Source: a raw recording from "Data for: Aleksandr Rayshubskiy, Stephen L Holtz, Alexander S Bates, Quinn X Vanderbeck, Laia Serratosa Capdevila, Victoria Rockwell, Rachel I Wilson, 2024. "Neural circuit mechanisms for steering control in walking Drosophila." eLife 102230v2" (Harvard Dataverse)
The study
The authors investigate neural circuits for steering in walking Drosophila. This part of the archive holds 177 two-photon trials of the central complex from four experimental and four control flies. File labels suggest that pump puffs (presumably ATP) were meant to activate P-EN1 neurons through the channel P2X2 while E-PG compass neurons were imaged.

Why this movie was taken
It is one trial from a control fly, inferred to carry P2X2 without the P-EN1 driver. No puff is logged, so puff times are unknown. The fly is living and inferred to be tethered on a ball; walking is not shown. Top: green is channel 1, inferred GCaMP6f in E-PG neurons (60D05); magenta is the red detector, source unknown. Bottom: green dF/F of the same field, black-red-yellow-white for 0 to 1.7, relative to each pixel's 20th percentile (divisor floored in dim areas). The neuropil is not named. 250 frames, 0.2421 s each, cover 0 to 60.5 s. Each frame averages 3 volumes of 16 planes, so depths overlap. Spatially smoothed, no motion correction: brain movement can alter dF/F, and mottling in dim areas may be noise. Scale and orientation unknown.

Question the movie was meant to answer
Does the green signal change over the minute in this control fly, and if so where and when?

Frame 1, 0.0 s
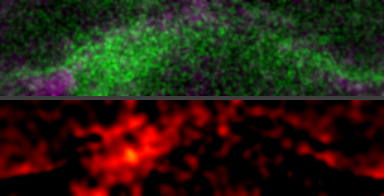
The E-PG neurons, inferred to carry GCaMP6f, are the fly's compass cells, and at the start of this trial their calcium is unevenly distributed. From other work, E-PGs have dendrites in the ellipsoid body wedges and send axons to the protocerebral bridge and the gall, and a single bump of their activity moves around the ring as the fly turns (PMC5440168). P-EN1 neurons receive E-PG input in the bridge and return it to the ellipsoid body shifted by one wedge, so they rotate the bump as the fly turns. ATP puffed onto P-EN1 cells expressing P2X2 should push the bump. This fly presumably lacks the driver, so ATP should have no such route, and any bump movement would more likely reflect the fly's own turning, internal drift or leaky expression.

Here the GCaMP signal arches around a darker centre, as expected for the upper part of the ellipsoid body ring around its opening. The bridge should carry one bump in each half, and only one broad patch is raised. That patch covers the brighter flank, so E-PG processes there are probably the active group, while the crown and far flank are near baseline. Narrow strips outside both flanks are also slightly raised. They could be axons leaving the ring or displaced tissue, which one frame cannot tell apart.

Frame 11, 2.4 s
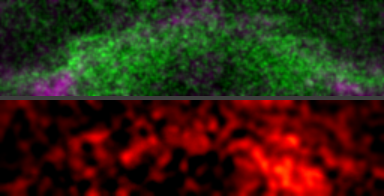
The most active group of E-PG neurons changes within 2.4 s, as expected if the compass is updating its heading estimate. Calcium on the first flank intensifies and extends toward the crown of the arch by 0.5 s, then withdraws toward the base of that flank by 1.2 s. It is weak by 1.9 s, and by 2.4 s a broad patch on the opposite flank is strongest, with raw GCaMP also brighter there.

No passage across the crown precedes this last step, and the signal was last seen sinking into the cut-off base. The bump may therefore have travelled through the unseen lower part of the ring, or jumped. A turn or drift could drive either, but walking and puff times are unknown.

A narrow curved strip outside the first flank lights up between about 1.0 and 1.9 s, while the base is active. Raw GCaMP brightens along it, so it is probably a bundle of E-PG axons leaving the ring, although the brain also drifts slightly during these first two seconds and may add to it.

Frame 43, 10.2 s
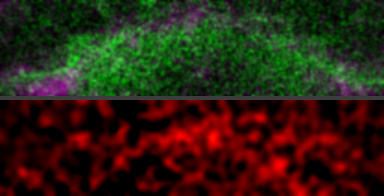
A strong bump of E-PG calcium appears on the far flank, opposite the larger red-channel landmark, while the near flank falls to its lowest levels, as expected when broad inhibition lets one group of compass neurons dominate. The patch seen at 2.4 s has faded by 3.6 s, and the arch stays near baseline at 5.1 s. Activity rises on the far flank from 5.6 s and dF/F reaches the top of its range at 6.1 to 6.3 s. Raw GCaMP there is more than twice its resting level while the landmarks barely move, so this is calcium.

The bump drops to about a third of that strength by 7.0 s, with its centre slightly nearer the crown, recovers on the far flank by 7.8 s, then slides onto the crown by 8.5 s and is gone by 9.0 s. By 10.2 s faint activity again spans the crown and far flank.

A single bump with no partner fits one ring. The dip and recovery could be a small swing of the heading estimate or a change of bump strength in place. In the quiet spells the bump may sit in the unseen part or weaken. A turn could drive the movement, but an unlogged puff cannot be excluded.

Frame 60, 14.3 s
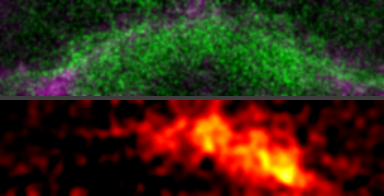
The E-PG bump re-enters and sweeps around the arch, as a ring-shaped compass would do during a turn. First, brief activity peaks low on the far flank at 10.4 to 10.7 s and sinks away by 10.9 s, leaving the arch near baseline. Calcium then rises at the cut-off base of the flank beside the larger red-channel landmark, faintly at 11.7 s and strongly by 12.1 s. It crosses the near flank to the crown in about half a second, and by 12.9 s the base is quiet while a broad arc spans shoulder, crown and far flank. Activity condenses at the crown at 13.6 s, then peaks low on the far flank at 14.3 s, leaving a weaker crown signal. Raw GCaMP follows these peaks while the red landmarks hold steady, so displacement is unlikely.

Leaving low on the far flank and reappearing about a second later at the near base is what a bump would do if it travelled on through the unseen lower part of the ring. That favours the quiet spell being a hidden bump over a weakened one. The later route was not simple: the 12.9 s arc may reflect a fast swing and partial return. The fly's own turning remains the likeliest driver, but neither walking nor puffs are known.

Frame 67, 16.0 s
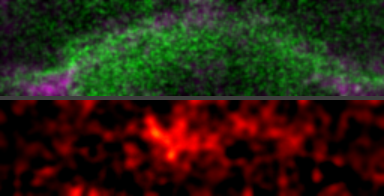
The E-PG bump swings back the way it came, then weakens while still on the crown and shoulder. Calcium low on the far flank drops by 14.6 s, leaving the crown most active. By 14.8 s the peak spans the crown and the adjoining shoulder on the side of the larger red-channel landmark, and by 15.1 s dF/F there reaches the top of its range. Raw GCaMP brightens at the same place while the landmarks hold nearly steady, so this is calcium rather than displacement. The reversal fits a turn in the opposite direction, though internal drift or an unlogged puff remains possible.

Activity eases through 15.3 and 15.6 s, holds across shoulder and crown at 15.8 s, then loses more than half its strength within one frame and is weak at 16.0 s, with its remnant still on the shoulder and crown. Neither base lights up strongly, so no exit from view is seen. This fall may therefore be a real weakening of the bump, unlike the quiet spell before 11.7 s. A quick jump to unseen wedges, leaving decaying GCaMP behind, could look similar.

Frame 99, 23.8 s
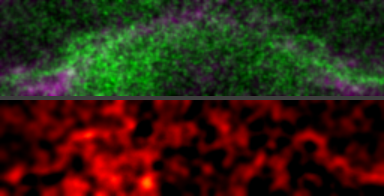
The E-PG bump partly rebuilds, fades, reappears at the near base and then stays quiet in view until a modest return at the end. After a dip at 16.3 s, weak to moderate calcium spreads from the shoulder over the crown to the far flank at 16.5 to 17.0 s, and is fading by 17.3 s. By 18.0 s activity has moved to the cut-off base of the flank beside the larger red-channel landmark, where it stays moderate through about 19.4 s. It is weaker by 19.9 s, and the arch is near baseline at 21.1 and 22.6 s. By 23.8 s a broad, moderate rise fills that flank, strongest low on its inner side, and raw GCaMP is brighter there too.

The rebound shows that the fall at 16.0 s did not end the bump. Its wide, faint profile fits either rapid movement or a bump not yet sharpened by inhibition. It then probably shifted to the edge of view and on into unseen wedges, though no continuous passage is seen and a weak bump remains possible.

A narrow strip along that flank's outer edge brightens with the base activity and outlasts it, while the landmarks hold still. It is probably a bundle of E-PG axons, perhaps from wedges just below the field.

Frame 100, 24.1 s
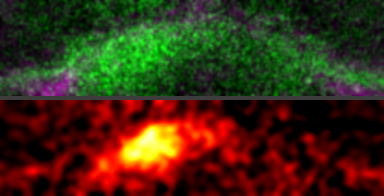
The E-PG neurons form a compact, strong calcium bump on the shoulder of the arch within a single 0.24 s frame, the sharpest onset among the frames described so far. The broad, moderate activity on the flank beside the larger red-channel landmark gives way to a peak near the top of the dF/F range between that flank and the crown. A weaker tail reaches toward the crown, and the far flank stays low. Raw GCaMP brightens on the shoulder and the upper part of the flank, while the cut-off base hardly changes.

This fits the bump moving up from the flank toward the crown, probably during a quick turn. Because the base keeps its moderate level at first, a weak bump suddenly strengthening higher up, for example as the fly starts to walk, is also possible, as is an unlogged puff.

The landmarks move no more than in an ordinary frame, so displacement hardly explains so broad a peak inside the neuropil.

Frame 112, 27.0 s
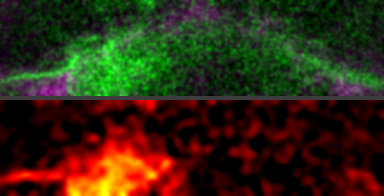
The E-PG bump swings up to the crown, strengthens, then travels back down the flank beside the larger red-channel landmark, so the compass probably registers a turn and then its reversal. The shoulder peak spreads to the crown by 24.5 s, and by 25.0 s calcium saturates the dF/F range across both, with a weaker tail onto the far flank. By 25.5 s it has condensed on the shoulder. It is much weaker and already on the flank at 26.0 s, and at 26.5 and 27.0 s it sits against the cut-off base while crown and far flank are near baseline.

This stepwise return supports a moving bump over simple strengthening in place at 24.1 s. The 25.0 s surge may partly reflect faster turning, but in other work E-PG bump amplitude rises only about 0.3% per degree per second (PMC5440168), so turning speed alone probably does not explain it. The later drop may be partly activity outside the view.

Raw GCaMP follows the shift. As the bump reaches the base, a thin strip running laterally from that flank brightens in place, as would E-PG axons leaving the ring for the gall. An unlogged puff cannot be excluded.

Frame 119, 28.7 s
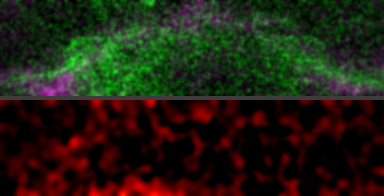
The E-PG bump drains out of the base of the flank beside the larger red-channel landmark, most likely moving into wedges below the field. Calcium there weakens at 27.2 s, shrinks against the cut edge at 27.5 s, then rebounds over the lower flank at 27.7 s. By 28.2 s only a faint remnant hugs the edge, and at 28.4 and 28.7 s the arch is near baseline apart from a weak rim there. This retreat continues the path down from the crown and favours exit over collapse in place, though a weakening bump, as might happen when a fly stops walking, would look similar.

The brief dip and rebound could be a small back-and-forth of the compass across the view edge, or a fluctuation in its strength.

The thin strip running laterally from this flank dims in step with the base and is gone by 28.4 s, as expected if it is made of axons from the same active E-PG neurons. Raw GCaMP also dims broadly inside the flank, which supports a real calcium fall.

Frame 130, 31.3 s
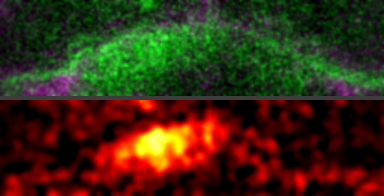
The E-PG bump returns up the flank beside the larger red-channel landmark and strengthens abruptly on the shoulder, much as it did at 23.8 to 24.1 s. The arch stays near baseline through 30.1 s, apart from small, flickering patches at that flank's base. Calcium then rises faintly over the lower flank by 30.4 s and more broadly at 30.9 s, and by 31.1 s it reaches the crown while still weak. By 31.3 s a compact peak near the top of the dF/F range sits on the shoulder, with a weaker extension to the crown, while the base has dimmed and the far flank stays low.

Re-entry at the base where activity was last seen supports a bump held at or just below the view. The slow start and sudden jump in strength suggest a weakly active compass boosted as the fly began turning, though an unlogged puff remains possible.

The landmarks move no more than usual at the onset, and raw GCaMP brightens at the same place, so this broad peak inside the neuropil is real calcium.

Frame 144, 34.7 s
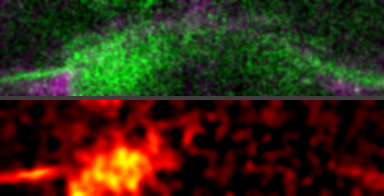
The E-PG bump makes a second out-and-back excursion, so the compass probably registers another turn and its reversal. By 31.8 s calcium spans the shoulder and crown, with a weak tail on the far flank, and by 32.6 s it saturates the dF/F range there. It condenses on the shoulder by 33.0 s, is much weaker and lower by 33.5 s, then recovers over the lower flank by 34.3 s and remains there at 34.7 s while the crown and far flank are quiet.

This closely repeats the path seen at 24.1 to 27.0 s, including the weakening on the way back. The base rises steadily from 33.0 s as the shoulder falls, so much of the dip may be a hand-over between groups that are each only partly active. The repeat could mean similar turns, or repeated unlogged puffs.

Raw GCaMP brightens broadly in the flank, supporting real calcium. The thin strip running laterally from it brightens with the base again, in place, which fits E-PG axons carrying the same activity out of the ring.

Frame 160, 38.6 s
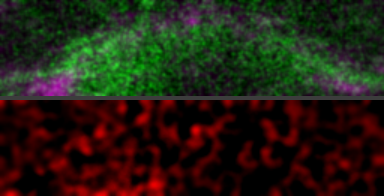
The E-PG bump makes a third, shorter excursion and then goes quiet. Calcium shifts from the lower flank to a compact, strong peak on the shoulder by 35.5 s, with only a weak tail toward the crown. By 36.0 s it is weak and spread from flank to shoulder, then at 36.7 s it strengthens again at the cut-off base.

This dip midway through the return resembles the one at 33.5 s. The broad, weak profile suggests the shoulder group was decaying while the base group was still rising, so a quick shift blurred by GCaMP6f and frame averaging may explain it.

By 37.4 s the arch is near baseline and stays there through 38.6 s, apart from faint base activity around 38 s. The last clear activity was at the base, so exit into unseen wedges is plausible, but a bump weakening as the fly stops is equally so. The shoulder peaks (24.1, 31.3 and 35.5 s) are unevenly spaced, but logged puffs in another trial of this fly are uneven too, so timing alone does not speak for or against puffs.

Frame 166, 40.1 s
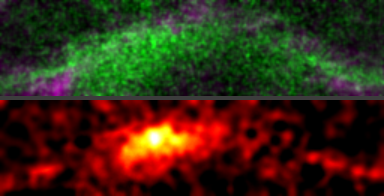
The E-PG bump returns for a fourth time, building in the middle of the visible arc instead of clearly entering from the base. The compass stays near baseline through 39.1 s. By 39.4 s faint calcium spreads from the lower flank beside the larger red-channel landmark toward the crown, and by 39.6 s it gathers moderately between flank and shoulder. At 39.8 s it is weaker and shifted toward the crown, then by 40.1 s it saturates the dF/F range on the shoulder, with a tail to the crown.

A broad, weak profile that sharpens and strengthens is what recurrent excitation with inhibition would produce as a faint bump regains strength, perhaps as the fly starts moving. That makes exit at 37.4 s less certain, though a fast re-entry blurred by frame averaging could look similar.

Raw GCaMP brightens on the shoulder too, and the landmarks move no more than usual, so the onset is real calcium. Thin strips outside both flanks brighten with it, which fits E-PG axons more than tissue movement. An unlogged puff remains possible.

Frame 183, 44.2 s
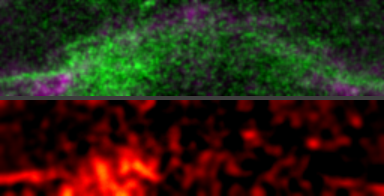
The E-PG bump holds on the shoulder for about 2.7 s, its longest stay there in the frames described, then returns down the flank beside the larger red-channel landmark. Calcium saturates the dF/F range from shoulder toward crown at 40.8 s, eases at 41.5 s, is distinctly weaker at 42.3 s without becoming wider, then peaks again in nearly the same place at 42.8 s. The centre of the activity stays within about 12° of arc throughout, so the compass keeps its position while its strength dips and recovers, perhaps as walking or turning speed varies.

By 43.2 s the bump is sinking down the flank, by 43.5 s activity is weak and spread from base to shoulder, and by 44.2 s only moderate calcium remains low on the flank, where raw GCaMP is bright. This third weak, broad profile during a return again fits a shift blurred by GCaMP6f decay and averaging.

As activity reaches the lower flank, the thin strip running laterally from it brightens, as it would if it holds axons of the same E-PG neurons. An unlogged puff remains possible.

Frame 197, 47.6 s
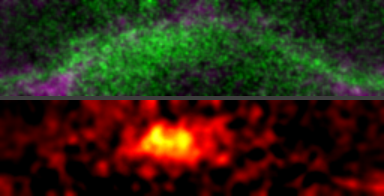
The E-PG bump fades at the base, stays faint for nearly 3 s, then reappears abruptly between shoulder and crown, its fifth such return since 24.1 s. Calcium low on the flank beside the larger red-channel landmark is almost gone by 44.7 s, and the arch is near baseline at 45.4 s. Weak activity returns at that base, clearest at 46.4 s and patchy at 47.1 s. By 47.6 s a compact peak high in the dF/F range spans shoulder to crown, the base has dimmed and the far flank stays low.

The faint base signal fits a weak bump waiting there until a turn, probably with renewed walking, strengthens and moves it. No intermediate position is seen, so strengthening in place is possible. The gaps between returns are irregular, roughly 4 to 8 s, which does not settle whether puffs were given.

Raw GCaMP brightens at the new peak, supporting real calcium. The lateral strip dims together with the flank by 44.7 s, as expected of axons from the same E-PG neurons.

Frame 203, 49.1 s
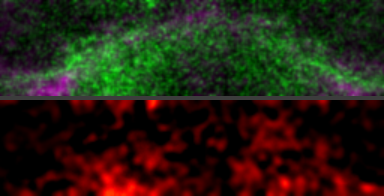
The E-PG bump peaks only briefly, then fades over about a second while it widens, and weaker activity reappears at its usual resting place near the base. Calcium between shoulder and crown saturates the dF/F range at 47.9 s, is clearly weaker by 48.1 s, with a faint extension onto the far flank, and is moderate and spread from flank to crown at 48.4 s. Faint activity lingers across near base, shoulder and crown at 48.6 and 48.8 s. By 49.1 s a modest rise sits against the cut-off base beside the larger red-channel landmark, with crown and shoulder near baseline.

The centre of the activity barely shifts while its strength drains away, so a true weakening of the bump, perhaps as a turn ends, looks likelier here than a swing. The base is already slightly raised from 48.4 s, however, so a quick hand-over to the base while the shoulder group decays remains possible.

The landmarks move little at the first drop, so tissue displacement is unlikely to explain it. An unlogged puff cannot be excluded.

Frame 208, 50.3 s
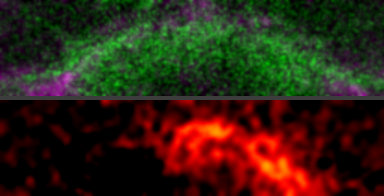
The E-PG compass now centres its activity on the far flank for the first time since about 14.3 s, so the fly's heading estimate has probably moved beyond the shoulder-and-base range of the recent excursions. Calcium at the base beside the larger red-channel landmark fades by 49.3 s, and the arch is near baseline at 49.6 s. Faint patches appear together on the crown and far flank at 49.8 s. By 50.1 s a moderate peak sits low on the far flank with weaker activity toward the crown, and by 50.3 s a broad arc of moderate strength spans both while the opposite flank falls to its lowest levels.

The bump may have gone through the unseen part of the ring and re-entered on the far side, or re-formed there after weakening; the simultaneous first patches leave this open. The arc's width, as at 12.9 s, could reflect motion blurred by GCaMP6f or a bump not yet sharpened by inhibition.

Raw GCaMP brightens in the same areas, and the small landmark shifts cannot explain so broad a change. A turn is likely, but an unlogged puff remains possible.

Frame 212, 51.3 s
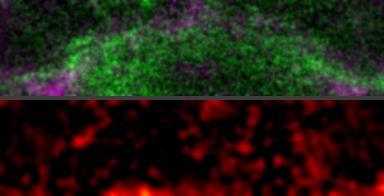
The E-PG bump shifts its peak toward the crown, then collapses across the whole arch, so the far-flank heading estimate lasts under a second in view. At 50.5 s calcium is strongest on the crown while the far flank weakens, as if the bump were moving back. By 50.8 s only weak patches remain on both, and by 51.0 s a faint remnant lies mainly on the far flank. The shoulder stays near baseline, so no passage across it is seen. This favours a true weakening, perhaps as a turn ends, although a quick jump out of view remains possible.

At 51.3 s signal appears in a shallow band along the cut-off edge, strongest at the base beside the larger red-channel landmark and weaker across the opening of the ring. The bump may be re-forming at its usual resting place, as at 49.1 s. The landmarks make one of their larger shifts at this moment, so tissue displacement may contribute to so thin a band. An unlogged puff cannot be excluded.

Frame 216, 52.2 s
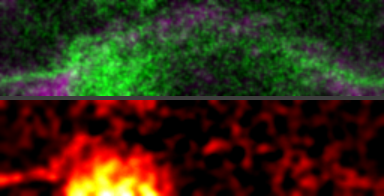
The E-PG compass rebuilds a strong bump at the base of the flank beside the larger red-channel landmark, so the far-flank excursion ends with activity back in its usual place. Calcium there is patchy at 51.5 s, near the top of the dF/F range by 51.8 s, and by 52.2 s it saturates at the cut edge and extends up the lower flank. Crown and far flank stay near baseline, as expected if broad inhibition silences the other wedges.

This growth in place over under a second fits recurrent excitation restoring a weakened bump, or a bump entering from unseen wedges; its true peak may lie below the field. Strength at the base also shows that the compass need not be weak there. The steady growth and brightening raw GCaMP mean that the edge band at 51.3 s was probably the onset of real calcium.

Narrow strips light up with the base: the curved one outside the flank first, at 51.8 to 52.0 s, then the one running laterally. They brighten in place, so they are probably E-PG axon bundles, the first perhaps serving wedges nearer the unseen part of the ring. A turn or an unlogged puff remains possible.

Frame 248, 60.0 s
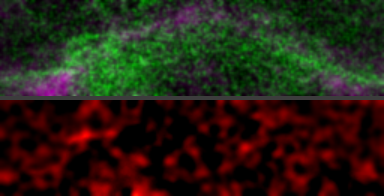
The E-PG bump stays associated with the base of the flank beside the larger red-channel landmark but waxes and wanes there, ending quiet. Calcium eases to a band at the cut edge by 53.5 s, spreads weakly up the flank toward the shoulder at 53.7 to 54.0 s, and is near baseline at 54.9 s. It jumps back by 56.1 s and builds to the strongest base activity of the minute at about 57 s, when raw GCaMP there is more than double its resting level and calcium reaches higher up the flank. It then declines to an edge remnant at 58.8 s and almost nothing at 60.0 s.

Crown and far flank stay low throughout, so the heading estimate probably hovers around the view edge, with the bump slipping into unseen wedges or truly weakening.

The curved strip outside the flank stays lit from 54.4 to 55.9 s while the base is mostly quiet. If it holds E-PG axons, the bump may have lingered just below the field before returning.

This control fly's compass thus changes repeatedly over the minute, presumably without P-EN1 activation. The fly's own turning is the likeliest driver, but walking and puff times remain unknown.

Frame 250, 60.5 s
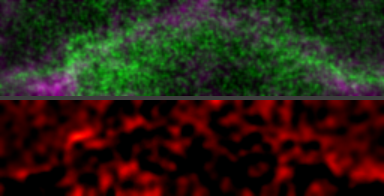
The E-PG compass stays quiet in view to the end of the trial, with no new bump forming over the last half second. Calcium across the arch remains near each region's low baseline. The faint patches at the base beside the larger red-channel landmark differ little from the mottling elsewhere and change from frame to frame, so they do not show the bump returning. Narrow strips outside both flanks flicker weakly. They may be E-PG axons with slight activity, but the landmarks also shift in the last frames, so this faint signal says little.

Raw GCaMP still outlines that flank while dF/F is low, so its resting brightness probably reflects indicator content and the density of E-PG processes, not ongoing firing. The bump may be weak, as might happen if the fly stands still, or sitting in unseen wedges. The trial ends without separating these, and with walking and puff times unknown, the cause of the earlier excursions also stays open.

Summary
E-PG neurons act as the fly's compass. In other work a single bump of their activity tracks heading around the ellipsoid body, and P-EN neurons rotate it (PMC5440168). Here, one dominant region of calcium repeatedly moved, strengthened and faded along an arch around a dark centre. This is most likely the upper part of the ellipsoid body ring: there is one bump, and other trials show more of the ring.

Activity began on the flank beside the larger red-channel landmark (the near flank), shifted to the far flank by 2.4 s, and peaked there at 6.3 s and again near 7.8 s. It touched the low far flank at 10.4 to 10.7 s, reappeared about a second later at the near base, and swept over the crown to the far flank (12.1 to 14.3 s). It then reversed, weakened by 16.0 s and briefly rebuilt at 16.5 to 17.0 s. From 24.1 to 47.9 s, five strong returns peaked between near shoulder and crown, most followed by activity lower on the near flank. The far flank was moderately active again at 50.1 to 50.5 s. Near-base activity then waxed and waned, strongest near 57 s, and ended quiet by 60.0 s. Turning is the likeliest driver, but walking was not shown.

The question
Yes: the GCaMP signal changes repeatedly. The movie answers whether, where and when clearly for the visible arch, but not why. The far flank is active at 2.4, 6.3, 7.8, 10.5, 14.3 and 50.3 s; shoulder or crown peaks occur at 15.1, 25.0, 32.6, 35.5, 40.1, 42.8 and 47.9 s; and the near base is strong at 12.1, 27.0, 34.3, 52.2 and 57 s, and moderate at 18.7 s. The arch is near baseline at 5.1, 21.1, 38.6 and 60.5 s. Raw GCaMP follows these changes while the landmarks mostly move very little, so displacement is not the main cause. Without puff times or walking, the movie cannot show whether ATP had any effect, and activity outside the view is missed. For comparison, most logged puffs in another trial of this fly were not followed by a large bump shift, whereas all four in one trial with P2X2 in P-EN1 were followed by a strong bump in the same sector.

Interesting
1. Bump strength and position may vary separately. Activity weakened and recovered at nearly the same shoulder position (40.8 to 42.8 s), and at 47.9 to 48.8 s it drained away with little shift of its centre. Turning speed changes E-PG amplitude only modestly in other work (PMC5440168), so arousal or walking itself may also set the gain. Moderate confidence; image the whole ring with ball tracking and compare amplitude with heading and speed.

2. The compass repeatedly returned to one sector. Five peaks between shoulder and crown, at irregular intervals, were mostly followed by activity lower on the same flank. This could reflect a preferred heading or a bias in the network. Low to moderate confidence, since unseen wedges are missing; compare longer trials in darkness and with a rotated visual cue.

3. Narrow strips outside the ring brighten in place when the near base is active, while the red channel hardly changes. They are probably E-PG axons heading for the gall or bridge, and one stays lit when the base is quiet (54.4 to 55.9 s), so it may report wedges below the field. Moderate confidence that the signal is calcium, low for the exact target; trace the strips to the gall and image them together with the whole ring.

